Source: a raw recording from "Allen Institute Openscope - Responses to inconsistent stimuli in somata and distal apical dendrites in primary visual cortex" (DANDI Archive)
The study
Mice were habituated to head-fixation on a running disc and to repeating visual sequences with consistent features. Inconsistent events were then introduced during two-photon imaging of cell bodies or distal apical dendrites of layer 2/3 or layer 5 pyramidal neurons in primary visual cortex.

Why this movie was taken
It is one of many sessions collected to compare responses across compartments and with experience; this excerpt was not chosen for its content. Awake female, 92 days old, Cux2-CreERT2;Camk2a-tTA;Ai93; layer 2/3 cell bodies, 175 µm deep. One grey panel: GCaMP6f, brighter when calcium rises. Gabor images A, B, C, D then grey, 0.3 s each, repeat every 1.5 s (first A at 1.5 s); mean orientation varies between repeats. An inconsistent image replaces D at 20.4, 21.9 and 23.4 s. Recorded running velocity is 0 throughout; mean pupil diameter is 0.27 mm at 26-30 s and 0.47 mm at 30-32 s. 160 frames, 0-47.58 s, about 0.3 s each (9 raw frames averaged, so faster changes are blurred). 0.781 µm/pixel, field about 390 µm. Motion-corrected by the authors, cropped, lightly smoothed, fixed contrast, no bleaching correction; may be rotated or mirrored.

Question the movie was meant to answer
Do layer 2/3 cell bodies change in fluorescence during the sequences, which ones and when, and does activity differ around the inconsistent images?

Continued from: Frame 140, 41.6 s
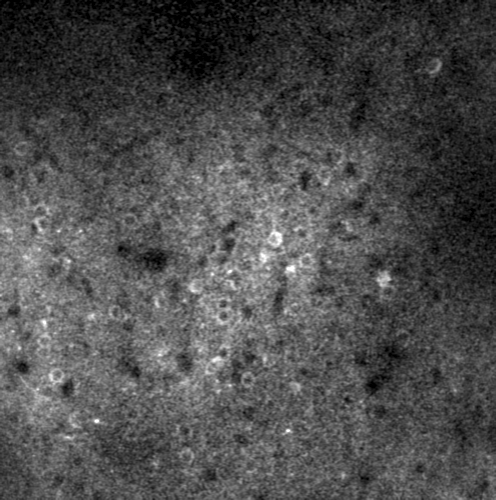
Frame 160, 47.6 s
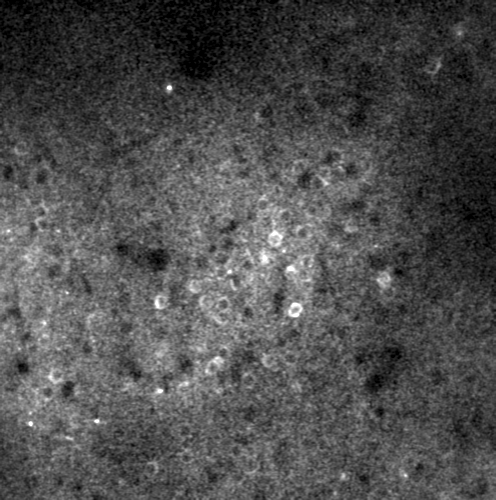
The layer 2/3 pyramidal neurons fire in small sets and then, at the end, in one of the largest groups of the excerpt. The 41.6 s pair has faded by 42.5 s, but both cells brighten weakly again at 42.8-43.1 s, from D into grey, with the cell beside the vessel gap. A soma capping that gap brightens at 44.3-44.6 s, around D; it is the one active at 1.8 and 37.7-38.0 s, around B, so it shows no clear preference. At 45.5 s, from B into C, a faint ring beside the stacked rings fills with signal, nucleus included at this contrast, suggesting many spikes. Its calcium has largely cleared by 46.7 s.

At 47.6 s, as D gives way to grey, the pair about 95 µm apart is bright together again, and the cell beside the vessel gap, already active at 47.0 s, joins them as at 43.1 s. About 11 active sites are detected across the field, as many as at 26.3 s. The pair was inconspicuous at 44.6 s, so its C-to-D drive is recurring but unreliable. It did so with a wide pupil, so small pupil size is not required for such co-activity. With only three inconsistent images, the excerpt shows no clear surprise signal but cannot exclude one.

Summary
Layer 2/3 pyramidal neurons fire sparsely because inhibition leaves few cells above threshold; spikes admit calcium, which brightens GCaMP6f until the cell clears it. Throughout the movie, individual neurons or small sets flared and usually faded within about a second, while most neighbours stayed near baseline. A bright central ring and a capped soma persisted, probably through high expression or sustained calcium, although the central cell also flared at 4.2 s. Two neurons about 95 µm apart fired together around the C-to-D transition at 3.9, 15.9, 26.3, 41.3-41.6, 42.8-43.1 and 47.6 s. No shared surge was seen around the replaced images (20.4-24.5 s). Activity was strongest at 26-30 s: at 26.3 s one neuron filled its soma and dendrites, at least six other somata and its partner brightened, and the neuropil rose by roughly 3-7% across the field, returning to baseline by 26.6 s. Four separated cells were bright by 27.2 s and further groups followed at 28.7-29.6 s. Firing was sparse at 32-40 s and rose again by 47.6 s. Quiet structure kept its pattern throughout, so depth movement explains little of this.

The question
The movie answers it partly. Somata clearly change fluorescence, and some do so at repeatable points. The more distant cell of the pair began to brighten 11 times, 8 of them in the 0.3 s average nearest D and 2 in the following grey; its partner fired mostly around D too. Both were active in six of about 31 repeats, more than their separate rates predict. Another soma brightened only around C (6.6, 12.6, 18.6, 35.0 s), and one beside the elongated vessel gap mainly from D into grey (5.7, 29.6, 31.1, 40.1, 43.1, 47.6 s). This suggests sequence-locked but unreliable responses; orientation varied and cells were picked from the same data, so tuning is not established. Around the inconsistent images, somatic onsets were 0, 0 and 1 in the replaced-D averages, against a mean of about 1.7 (SD about 2) for expected D. The one cell, at 23.3 s, also fires around expected D. Three replacements cannot exclude a surprise response, and one or two spikes are often missed in such imaging [PMC8060029].

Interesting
1. Two neurons about 95 µm apart repeatedly became active together around C to D, yet each also fired alone (12.9 s for one, 23.3 s for the other). They may share inputs or belong to one ensemble that needs a suitable orientation; I am fairly confident in the pairing and phase, not in the cause. Traces across the session sorted by orientation, with shuffled repeats, would test it. The cells of 29.3-29.6 s are a different pair, also weakly co-active at 17.4 s.

2. At 26.3 s the dendrites filled for about 45-50 µm, then lost about 70% of their signal by 26.6 s while the soma stayed bright. Back-propagating spikes with faster dendritic clearance would explain this. The field-wide neuropil flash points to shared input; brief aberrant discharges occur in a minority of mice of this genotype [PMC5604087], but one event aligned to D cannot distinguish them. Counting such flashes across the session, with local field potential, would.

3. Co-activity at 26-30 s coincided with a small pupil, but firing was sparsest at 24-26 s with a similarly small pupil, and 47.6 s matched the 26.3 s count with a wide one. Across 2 s bins pupil size and active-cell count were not clearly related (rank correlation 0.14), so a low-arousal explanation is weak here. The whole session could test it.

